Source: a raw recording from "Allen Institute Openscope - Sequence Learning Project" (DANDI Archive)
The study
Head-fixed mice passively watch three 2 s natural movie clips (A, B, C) while a two-photon microscope images four visual cortical areas at two depths each. Sessions in random order, with a grey screen, come before and after training on the fixed order A-B-C. The study asks whether cortical neurons come to predict a learned sequence.

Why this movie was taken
It is one excerpt of many, not chosen for what it shows. Awake female mouse 677038 (106 days, Cux2-CreERT2;Camk2a-tTA;Ai93), two earlier training sessions, 38 min into a random-order session; anteromedial visual cortex (AM), 171 µm deep. GCaMP6f in upper-layer excitatory neurons brightens when a cell fires. Left: fluorescence, fixed contrast. Right: same field as dF/F against each pixel's median in this clip, black 0% to white +24%; flickering speckle is noise. 142 frames, 0 to 59.26 s, about 0.42 s apart, each averaging 4 raw frames; smoothed, shrunk, motion-corrected by the authors; bleaching not corrected. Pixels 1.18 µm. Onsets (s): A -1.3, 14.8, 22.8, 32.8, 50.8, 56.8; B 0.7, 6.7, 8.7, 10.7, 12.8, 28.8, 36.8, 44.8, 54.8; C 18.8, 20.8, 24.8, 46.8, 52.8; grey 2.7, 4.7, 16.8, 26.8, 30.8, 34.8, 38.8, 40.8, 42.8, 48.8, 58.8. Running speed is listed as 0 throughout.

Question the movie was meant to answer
Which cells or regions, if any, change in fluorescence during the clip, and is there any relation to the stimuli?

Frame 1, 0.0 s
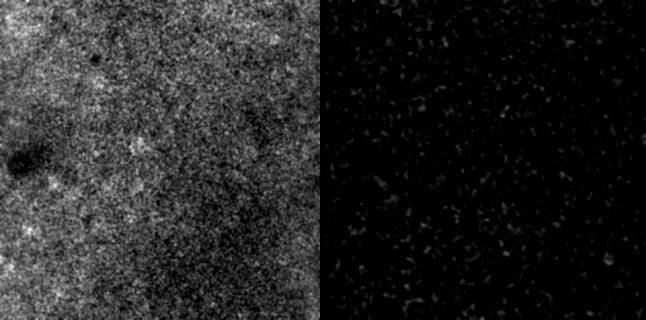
The tissue is layer 2/3 of the anteromedial area, a higher visual area, where Cux2-lineage excitatory neurons carry GCaMP6f. These cells pool visual input from primary visual cortex and neighbouring areas with feedback and local inhibition. When one fires, calcium enters through voltage-gated channels and binds GCaMP6f, which brightens within roughly a hundred milliseconds and fades over several hundred more. A short burst should therefore span only one or a few of these frames. Small events will be missed: in mice of this genotype, under wide-field imaging conditions, only about 16% of single spikes and 24% of spike pairs were detected (PMC8060029). Upper-layer cells are known to fire sparsely, so most should be silent at any moment.

The random order of A, B, C and grey lets responses to a clip's content be separated from any learned expectation; in this short excerpt, only repeated, time-locked responses would be persuasive.

At this moment clip A has been on for about 1.3 s and no cell is strongly active. The mostly black dF/F means the whole field lies below its median for the clip, which by itself says nothing about firing. One faint, soma-sized patch low on the far side from the large dark gap could be weak activity, but one frame cannot tell. Resting fluorescence is a diffuse haze, probably neuropil, with few distinct somata; the dark gap is probably a blood vessel, which lacks indicator.

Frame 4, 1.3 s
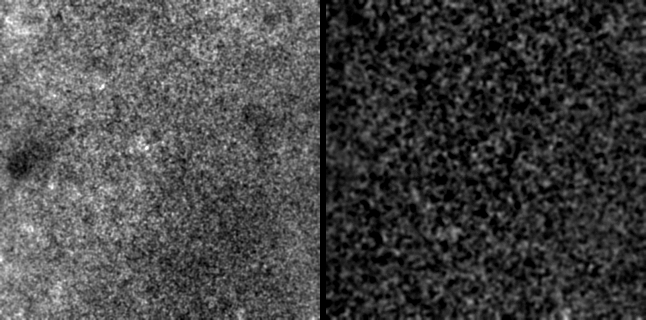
No layer 2/3 cell clearly responds to the first clip B in its opening second; what rises is light shared by the whole field. The field is dimmest at 0.4 s, while A is still on, is still low at 0.8 s, then steps up in one frame by 1.3 s, about 0.6 s after B replaced A, and stays up at 1.7 s. Calcium entry into visually driven neuropil would brighten indicator-rich tissue most. Instead dim and bright tissue gain the same absolute amount, and the large vessel-like gap, which should lack indicator, lightens almost as much. Light added everywhere, probably from the stimulus screen, fits best, though one onset cannot link it to B.

Brain movement explains this less well. The field shifts sideways by less than half a micrometre, and the fading of a small dark hole, probably a vessel in cross-section, is hardly larger than frame-to-frame noise.

A soma-sized patch in the lower half stands slightly above the raised background, but only in this frame, so it may be noise. The faint patch seen earlier was gone by 0.4 s, so it was a brief weak event or noise.

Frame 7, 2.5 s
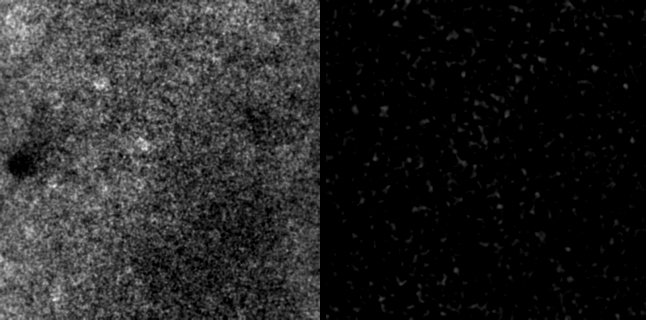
Layer 2/3 stays quiet as B runs on, and the shared rise ends with the clip still showing. Light across the field is raised at 1.7 s, slightly lower at 2.1 s, and below the clip median almost everywhere by 2.5 s, just before grey at 2.7 s. The grey screen therefore cannot have caused the fall, but a change in B's own brightness could.

A decline in neuropil calcium should cost bright, indicator-rich tissue far more than dim tissue. Here both lose nearly the same absolute amount and the vessel-like gap darkens with them, so loss of stray screen light is the simpler explanation. The tissue does not shift measurably, and its fine structure keeps its contrast, so movement in depth is not needed.

A bright point at 1.3 s is followed by a soma-sized patch by 2.1 s without a matching dF/F rise, probably a cell body visible at rest rather than firing. The soma-sized patch noted in the lower half is gone by 1.7 s, and no cell stays active through B.

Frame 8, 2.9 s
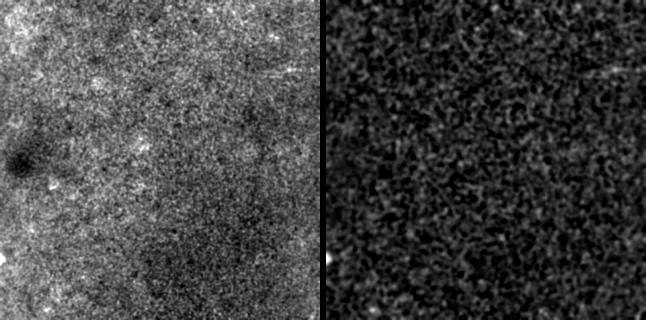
A few cells or processes become active just as grey replaces B, standing out locally in three places. A cell or process cut off by the field edge, below the vessel-like gap, becomes very bright, and a small spot, about soma size or less, appears low on the same side. Near the opposite edge a thin, near-horizontal streak with a bright bead brightens, possibly a dendrite or axon filling with calcium, or a bright point smeared along the scan lines.

Firing could explain these, since calcium rises fast and an offset response is possible within a few hundred milliseconds. But grey began only about 0.2 s earlier, and one transition cannot show a link.

The field rises too. Most of that step is a constant amount added everywhere, including the gap, as the screen's return from a dim scene to grey would give. Bright tissue gains about a quarter to a third more than dim tissue, however, so the indicator itself probably contributes: some neuropil calcium may be rising alongside. The small vessel-like hole keeps its usual contrast, which gives no sign of a change in focus.

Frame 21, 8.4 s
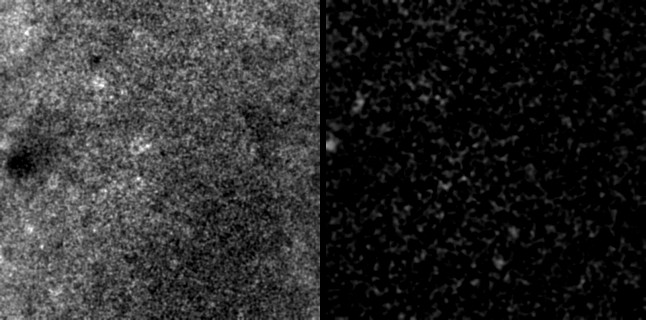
Individual layer 2/3 cells fire in brief, scattered bursts while the screen is grey. At 3.4 s the cell beside the small vessel-like hole and another in the lower half, away from the large gap, brighten and fade within about a frame. Three soma-sized cells, well apart, turn on at 4.6 s, about two seconds into grey, and are brighter still at 5.0 s. At 5.5 s the cell beside the hole fires the strongest burst of its own in this stretch; at 6.3 s a different cell far from the gap peaks. Each burst lasts one to three frames, as calcium entry and clearance would give. Resting tissue also brightens by roughly a tenth around 5.5 s, in proportion to its indicator, so neuropil calcium is probably raised while these cells fire. With no clip on, this is spontaneous or internally driven activity.

Clip B begins at 6.7 s and recruits no comparable group; one small spot near the upper edge is raised at 7.1 and 7.6 s. The shared light is up at 7.6 s and low again at 8.4 s, with B still on, much as during the first B. The gap lightens and darkens with it, which favours stray screen light over neuropil. Only weak patches remain now.

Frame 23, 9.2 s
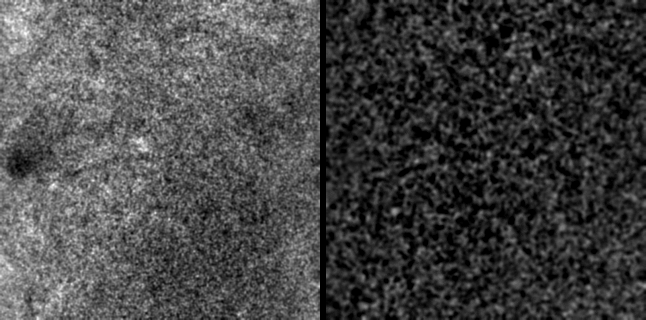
The upper-layer cells stay almost silent as the third clip B begins, while the shared light repeats its B course. The field sinks further at 8.8 s, about 0.1 s after onset, then rises everywhere by 9.2 s, in one frame. A similar rise came about 0.6 s after the first B, and the field was also raised 0.9 s into the second, so the timing is becoming tied to the clip.

Visual drive to neuropil is not the likely cause. Dim and bright tissue gain the same absolute amount, and the indicator-free gap lightens as well, as expected if B's changing brightness adds stray light to the detector. Brain movement is not needed: the tissue stays in register, and the small vessel-like hole looks fainter at 9.2 s mainly because light is added over it.

Individual cells take no part in the rise. The weak patches at 8.4 s have faded by 8.8 s, when a small spot in the lower half, on the side of the large gap, brightens for one frame, and no soma clearly stands out at 9.2 s.

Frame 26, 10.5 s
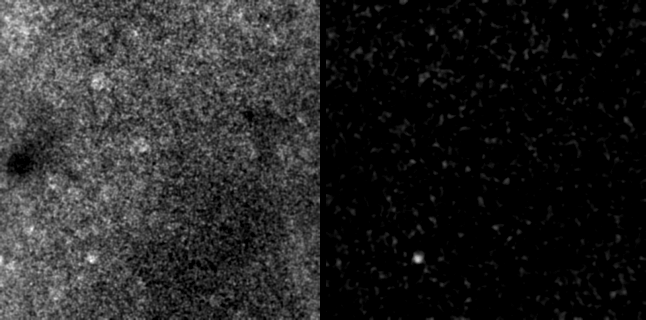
One upper-layer cell, or a bright process, turns on late in the third clip B and stays active while the light around it falls. In the lower half, on the side of the large gap, its GCaMP6f signal appears at 10.1 s and is as strong or stronger at 10.5 s. It lies where a small spot brightened for one frame at 8.8 s, only 0.1 s after B began, so this cell probably fires in repeated short bursts rather than at one moment of the clip. Calcium entry is more likely than the shared field change, which moves the other way. A weaker rise at the central pair of somata at 9.7 s, about 1 s into B, is gone by 10.1 s and could be brief firing.

The shared light stays raised to 10.1 s, then drops in one frame about 1.8 s after onset. It was also low about 1.7 to 1.8 s into both earlier Bs, so its tie to B strengthens. The drop takes the same absolute amount from dim and bright tissue, and the indicator-free gap darkens, so less stray light from the screen, not falling neuropil calcium, is the likely cause.

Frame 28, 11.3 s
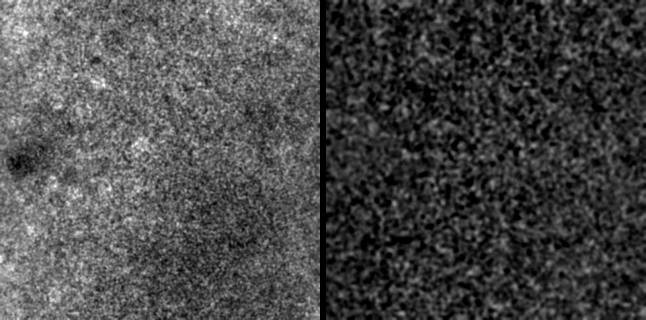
The shared signal climbs again as the fourth clip B begins, with no cell clearly joining it: fluorescence rises slightly by 10.9 s, about 0.2 s after onset, and clearly across the field by 11.3 s. Similar rises came about 0.5 to 0.6 s into the first and third Bs, so the link to B is now stronger. Synchronous calcium entry into visually driven neuropil would brighten indicator-rich tissue most, but the dim lower tissue gains at least as much, and the large vessel-like gap, which lacks indicator, lightens too. That is the pattern expected if brightening clip content adds stray screen light. A small dark hole is still visible at 11.3 s, so movement in depth explains this rise less fully.

The lower-half spot has vanished by 10.9 s. Frames are 0.42 s apart, long enough for a modest GCaMP6f transient to clear largely between them, so its quick loss still fits a short burst. A weak soma-sized patch just above the large gap lasts only that frame, and no cell stands out at 11.3 s.

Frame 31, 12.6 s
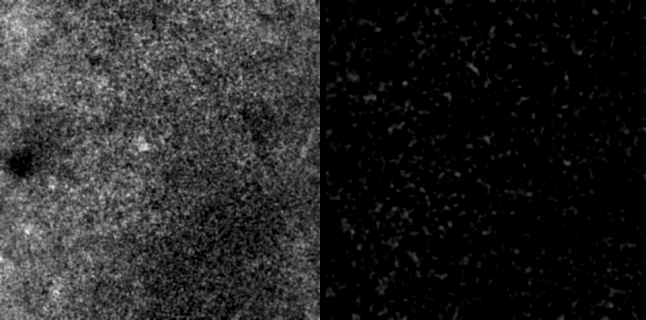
The upper-layer tissue repeats its B-locked cycle: GCaMP6f signal stays raised at 11.3 and 11.8 s, slips by 12.2 s, then collapses below the clip median by 12.6 s, about 1.9 s into the fourth B. All four Bs so far have ended low, and the first showed the same small dip before its collapse. Some link to the clip's content is now likely.

Neural calcium is still not the best explanation. The indicator-free gap darkens along with the tissue, and dF/F falls furthest in the dim lower tissue on the side away from the gap, as expected if a constant amount of light is removed everywhere. The small vessel-like hole remains visible throughout, so movement in depth fits less well here. Stray screen light following clip brightness now seems the simplest account, though a neuropil component cannot be excluded.

No cell fires convincingly. The central soma stays visible in fluorescence without a matching dF/F rise, so it is probably bright at rest, and a small elongated patch at 11.8 s does not persist.

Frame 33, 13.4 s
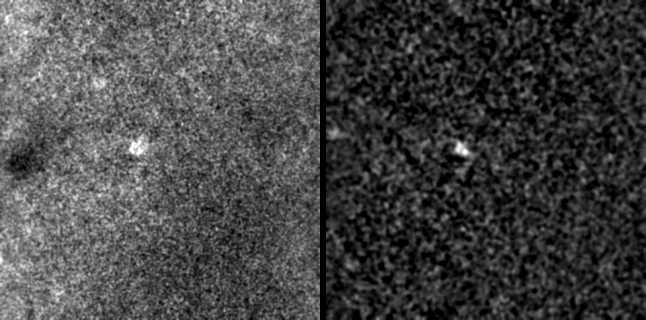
A cell touching the central upper-layer soma probably fires about 0.6 s into the fifth clip B. Two neighbouring cell bodies lie here, their centres about 11 µm apart. The larger resting ring barely changes, while the smaller neighbour, on the side of the large gap, becomes compact and bright by 13.4 s, well above its surroundings in dF/F. It was quiet at 13.0 s, 0.2 s after onset, so a burst admitting calcium within one frame would produce this.

The slight displacement from the resting ring is therefore a change of cell, not tissue movement; the field shifts by less than half a micrometre, and the small vessel-like hole is fainter by little more than noise. The same neighbour brightened weakly about 1 s into the third B, but two events at different delays do not establish a response to B.

The shared light again climbs from its low phase, slightly by 13.0 s and clearly by 13.4 s, keeping the B timing. Dim and bright tissue rise equally and the gap lightens, so stray screen light remains the best explanation. A weak patch above the gap is uncertain.

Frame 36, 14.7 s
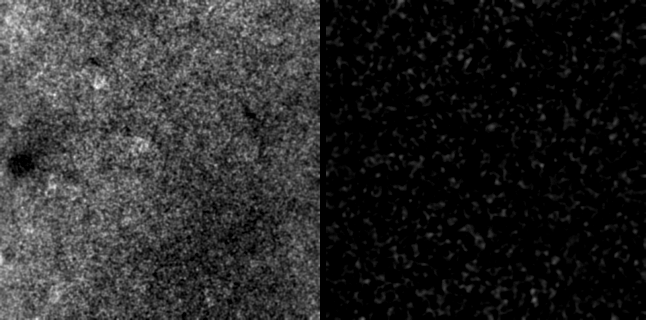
The neighbour of the central soma reaches its peak and then falls silent within the fifth clip B. Its GCaMP6f signal strengthens from 13.4 to a compact, very bright soma at 13.9 s, 1.1 s after onset, while the surrounding light does not rise further. The larger resting ring beside it stays dim, which confirms that these are two cells. Only a small remnant of the active one is left at 14.3 s and none at 14.7 s. A rise over two frames and a brief remnant fit a spike burst followed by calcium clearance, strengthening that reading. Loss of focus need not be invoked, because the ring next to it stays visible throughout.

The shared light falls at 14.3 s and is below the clip median by 14.7 s, 1.9 s into B: all five Bs have now ended this way. Dim and bright tissue lose similar absolute amounts and the gap darkens too, so the likely cause is the screen dimming late in the clip. Another soma-sized patch at 14.3 s lasts one frame and is uncertain.

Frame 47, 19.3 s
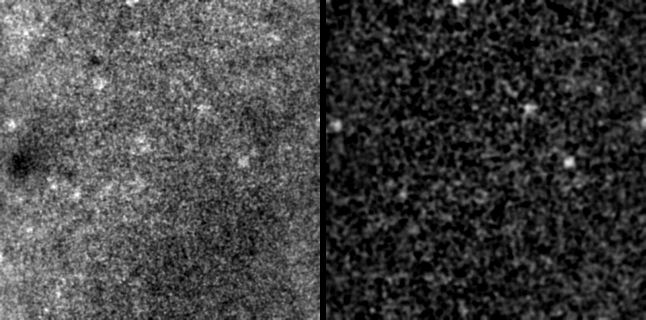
Several separate upper-layer cells probably fire in a staggered sequence as the first clip C of this excerpt begins. Two are already bright at 18.9 s, only about 0.1 s after onset: one on the side away from the large gap, with a small companion spot, and one at the field edge. Both are dimmer by 19.3 s, when other soma-sized spots are rising in the upper half, above the large gap and at the upper edge. None was evident at 18.5 s. Scattered spike bursts explain this better than a shared light change. The first two start so close to onset that they may not be answering C at all, whereas the later ones come at a plausible visual delay; one onset cannot establish a response.

Clip A recruits no clear cells. The shared light stays low through A, is lowest at 16.4 s, and jumps at about grey onset (16.8 s), by similar amounts in dim and bright tissue, as the indicator-free gap lightens. Such a prompt rise to grey, after low signal in A now and at 0 s, fits stray light from the screen.

During grey, a soma-sized spot and a smaller one brighten at 17.7 s but are gone by 18.5 s, possibly brief spontaneous firing.

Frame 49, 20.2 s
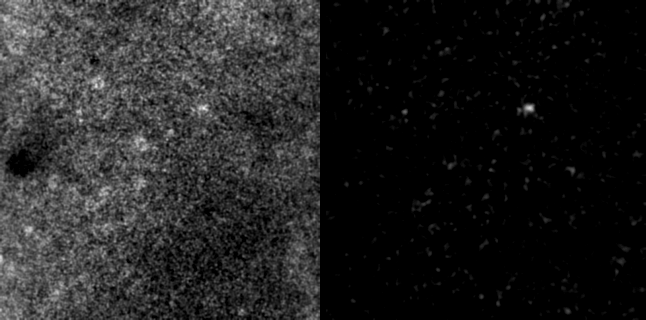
One upper-layer cell in the upper half, on the side away from the large gap, fires the clearest burst of clip C so far. Its GCaMP6f signal is weak 0.5 s after onset, very bright at 19.8 s and still raised at 20.2 s, at the same place, while the surrounding light falls below the clip median. A fast rise with fading over several hundred milliseconds fits calcium entry and clearance.

The other spots at 19.3 s are gone by 19.8 s, a loss quick enough for short bursts that had begun earlier. Several new patches then appear, including one low in the field and a hooked, partly ring-shaped one, perhaps a cell body around its indicator-free nucleus. Spots look drawn out along the scan lines at 19.8 s, and this frame matches the average tissue least well, so a brief jerk may have distorted them; the upper cell is trustworthy because it lasts three frames in one place.

The shared drop comes within 1.4 s of C onset, takes about the same amount from dim and bright tissue and darkens the gap, so stray light is the likely cause. A single C cannot establish tuning.

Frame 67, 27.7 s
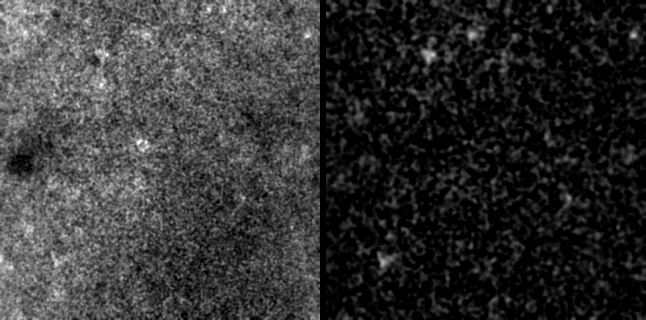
The larger central cell, whose resting ring has been visible throughout, fires a strong burst late in the third clip C, about 1.7 s after onset. Its soma becomes compact and very bright at 26.5 s while the surrounding light is low, is nearly back to its resting ring by 26.9 s, and remains a dim ring at 27.7 s, probably cytoplasmic GCaMP6f around a nucleus that excludes it. The cell holds its position, so calcium entry is the likely cause. This is not the gap-side neighbour that burst in the fifth B; that cell stays quiet here.

The upper cell that burst during the first C is silent at 21.4 and 25.2 s, 0.6 and 0.4 s into the next two Cs, which makes a reliable early C response less likely. Two other cells are bright at 24.8 s, just as the third C begins, too early to be answering it. Another fires low in the field during A, and several scattered ones during grey. This looks sparse and variable.

The shared light is low in A and late C but raised in grey, as stray light would predict. Separately, tissue structure is fainter by about a tenth from 20.6 to 22.7 s, in proportion to indicator, perhaps from lower neuropil calcium or a focus change.

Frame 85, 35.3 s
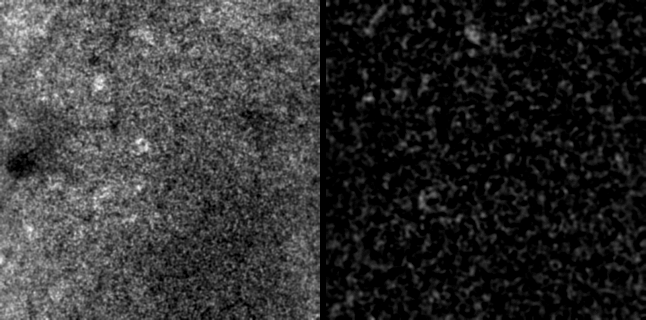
Layer 2/3 cells fire in two crowded episodes here, one with no clip on and one in clip A. At 28.6 s, late in grey, about eight cells brighten together, mostly around and below the large gap; most are gone by 29.0 s, as B begins. At 33.2 s, 0.4 s into A, again about eight light up across the field. Most fade over the next frames, but a cell between the gap and the central soma is bright at 33.2 s and still active at 34.5 s. Joint firing could reflect shared input from A, but earlier As recruited no such group and grey produced one, so tuning is not shown.

One member, beyond the central soma, had already fired in B: it is weak at 29.4 s, strong at 30.3 s and brightest at 30.7 s, decays into grey at 31.1 s and is silent by 31.5 s. It fires again from 33.2 to 34.0 s. All these cells are at baseline by 35.3 s.

Unlike the earlier steps, the dimming through grey to 31.9 s and the rise at 33.2 s are largest in bright, indicator-rich tissue, while the gap hardly changes. Neuropil calcium probably sinks and then rises with the group, though a focus change could also contribute.

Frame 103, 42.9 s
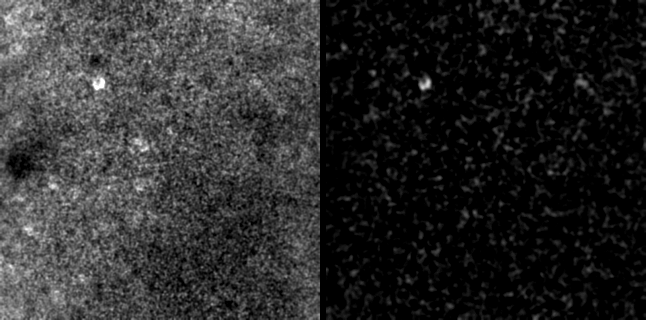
Layer 2/3 cells keep firing in brief, scattered bursts with no clip on, so much of this activity is probably spontaneous or driven by internal state. At 39.1 s, 0.3 s after B gave way to grey, two well-separated cells are strongly active, one below the large gap and one in the dim tissue beyond it, its dark centre probably an indicator-poor nucleus. They could have started firing late in B or at its offset. Both fade over the next two frames, the second more slowly, and are silent by 40.3 s, when a cell cut off by the field edge flares and stays bright at 40.8 s, perhaps the one seen at 2.9 s.

At 42.9 s, after about 4 s of uninterrupted grey, the cell beside the small vessel-like hole brightens as a ring. Cell and hole hold their places, favouring calcium entry over movement. It fired in earlier grey too and was only weakly raised 1.0 s into this B, so nothing ties it to B.

The shared light is raised in B again and low at its end. A slighter dimming under unchanged grey, near 41 to 42 s, is somewhat larger in bright tissue than in dim, so it probably reflects the indicator and does not count against stray light as the cause of the B cycle.

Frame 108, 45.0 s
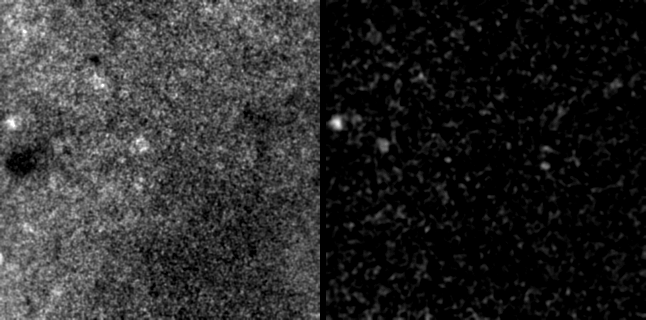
Two neighbouring layer 2/3 cells just above the large gap fire together at 43.7 s, about 5 s into uninterrupted grey, so no clip explains them. The inner cell dims in place through 44.1 s to a trace at 44.6 s, the gradual fading expected of calcium clearance. The cell nearer the field edge fades sooner, then brightens again at the same spot at 45.0 s. That is only 0.2 s after B onset, close to the visual latency, and it had already fired in grey, so this is weak evidence for a response to B. Local shared input could explain the pair, which lie about 30 µm apart, but one coincidence cannot show it.

A different cell, far across the field, flares at 44.1 s and is gone by 44.6 s; it appears to be one that was bright as the first C began, so it is not tied to either stimulus. The ring-shaped cell also drops out of dF/F by 43.3 s. The vessel-like hole keeps its usual contrast through these frames, so short bursts, not loss of focus, probably explain the quick declines. The shared light stays low at 45.0 s, too early in B for its usual rise.

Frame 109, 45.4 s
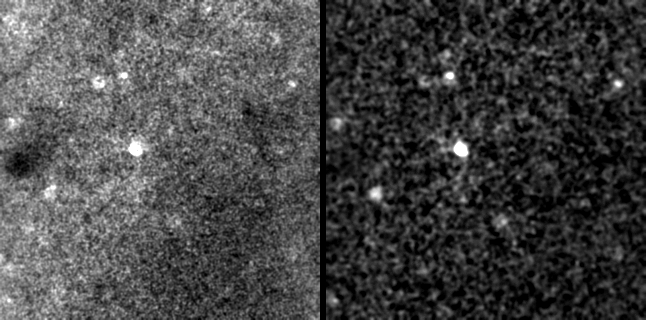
The gap-side neighbour of the central soma fires a strong burst about 0.6 s into this clip B, the same delay at which it began to fire in the fifth B. A compact, saturated soma appears in one frame, far above the modest rise around it, as fast calcium entry would produce. The bright body sits beside the larger resting ring because it is a separate cell, the one active in the fifth B; the cell that burst late in a C was the ring. This strengthens the case for a B-related response in the neighbour, but several other Bs drew only weak signal or none from it.

Several scattered cells brighten in the same frame, including one below the large gap and one far across the field, about eight in all. Joint firing is the likely reason: bright, indicator-rich tissue gains more than dim tissue, so neuropil calcium probably rises with them, and the field does not shift appreciably. The edge cell is already fading.

Under this lies the usual B step in shared light, which also lightens the gap. Any true neuropil response here is added to it, and it was not a feature of the earlier Bs.

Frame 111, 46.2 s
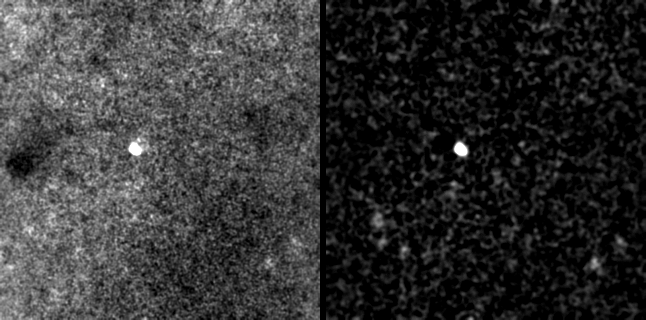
The neighbour of the central soma sustains its burst through clip B, which makes real firing much more likely than a passing focus shift. The soma stays saturated at the same spot at 45.8 and 46.2 s. It looks largest 1.0 s after onset and only slightly smaller at 1.4 s, while the shared light sinks around it. Repeated spikes probably keep calcium entry ahead of clearance, though saturation hides the true peak. A faint thread below the soma at 45.8 s may be a dendrite filling with calcium, but it is close to noise.

This course resembles the same cell's burst in the fifth B, with onset near 0.6 s and greatest extent near 1 s, but it lasts longer. The B link is strengthened but not reliable, since several other Bs drew no such burst.

The other spots at 45.4 s are nearly all gone by 45.8 s. Four different small spots replace them, and by 46.2 s only weak patches remain, so a lasting co-active group is not supported.

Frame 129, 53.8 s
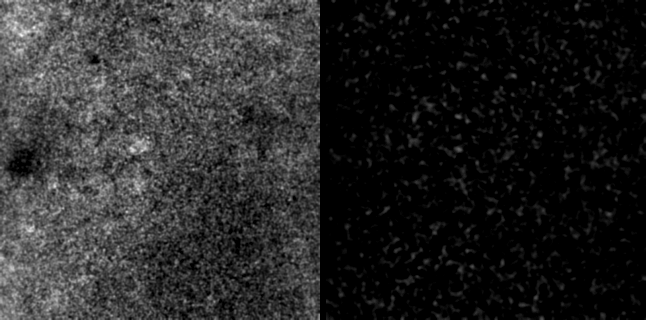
A scattered group of upper-layer cells fires about 0.5 s into clip A, the most crowded activity after 48 s. At 51.3 s one cell near the upper edge saturates beside two weaker neighbours, and two others brighten well apart in the lower half, with no rise in the shared light. At 51.7 s a further cell near the upper edge turns on and the lowest cell is at its brightest. Streaking around the central soma at 51.3 s suggests a jerk during scanning that may have smeared some spots, but the cells lasting two frames are real. All are gone by 52.5 s, when another cell, some 30 µm from the ring-shaped one, is active. The lowest cell had fired as strongly in grey at 49.2 s, and earlier As drew no such set of cells, so tuning to A is not supported.

The burst beside the central soma outlasts B: it is still strong at 46.7 s, fading at 47.1 s and over by 47.5 s, while a cell below the gap peaks at 47.1 s. The upper cell that burst 1.0 s into the first C is silent 0.7 and 1.0 s into these two Cs, further weakening a reliable C response.

The shared light is raised early in the first of these Cs, then low in late C and grey. Grey has drifted darker over the minute, so its level now does not argue against stray light.

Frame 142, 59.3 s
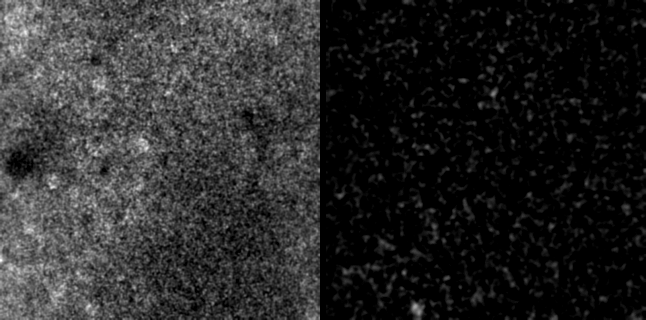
Individual layer 2/3 cells keep firing sparsely across stimuli, while the shared light follows clip B once more. The field is very dim late in C at 54.6 s, raised 0.7 s into B, and still partly raised at 1.5 s. Dim and bright tissue rise by the same absolute amount and the gap lightens, whereas the small vessel-like hole keeps its contrast, so stray screen light explains the cycle better than movement or neuropil calcium.

Neither of the central pair fires at the B time points here, though the gap-side neighbour was strong in two earlier Bs, so its response to B is at best unreliable. Instead, a cell just below the large gap fires strongly at 56.3 s; it had also fired in grey. During A, a cell above the gap is active from 57.2 to 58.0 s, about 12 µm from the edge cell that fired earlier in grey and so probably its neighbour, and one in the dim tissue flares at 57.6 s. Both are silent or nearly so by 58.4 s. At 58.8 s, as grey begins, one of the upper cells that fired in A at 51.3 s is bright again.

Overall, the timing of the shared light with B is the most repeatable relation, but it is probably not neural. No cell shows a reliable, clip-specific response, and one minute cannot test prediction of the sequence.

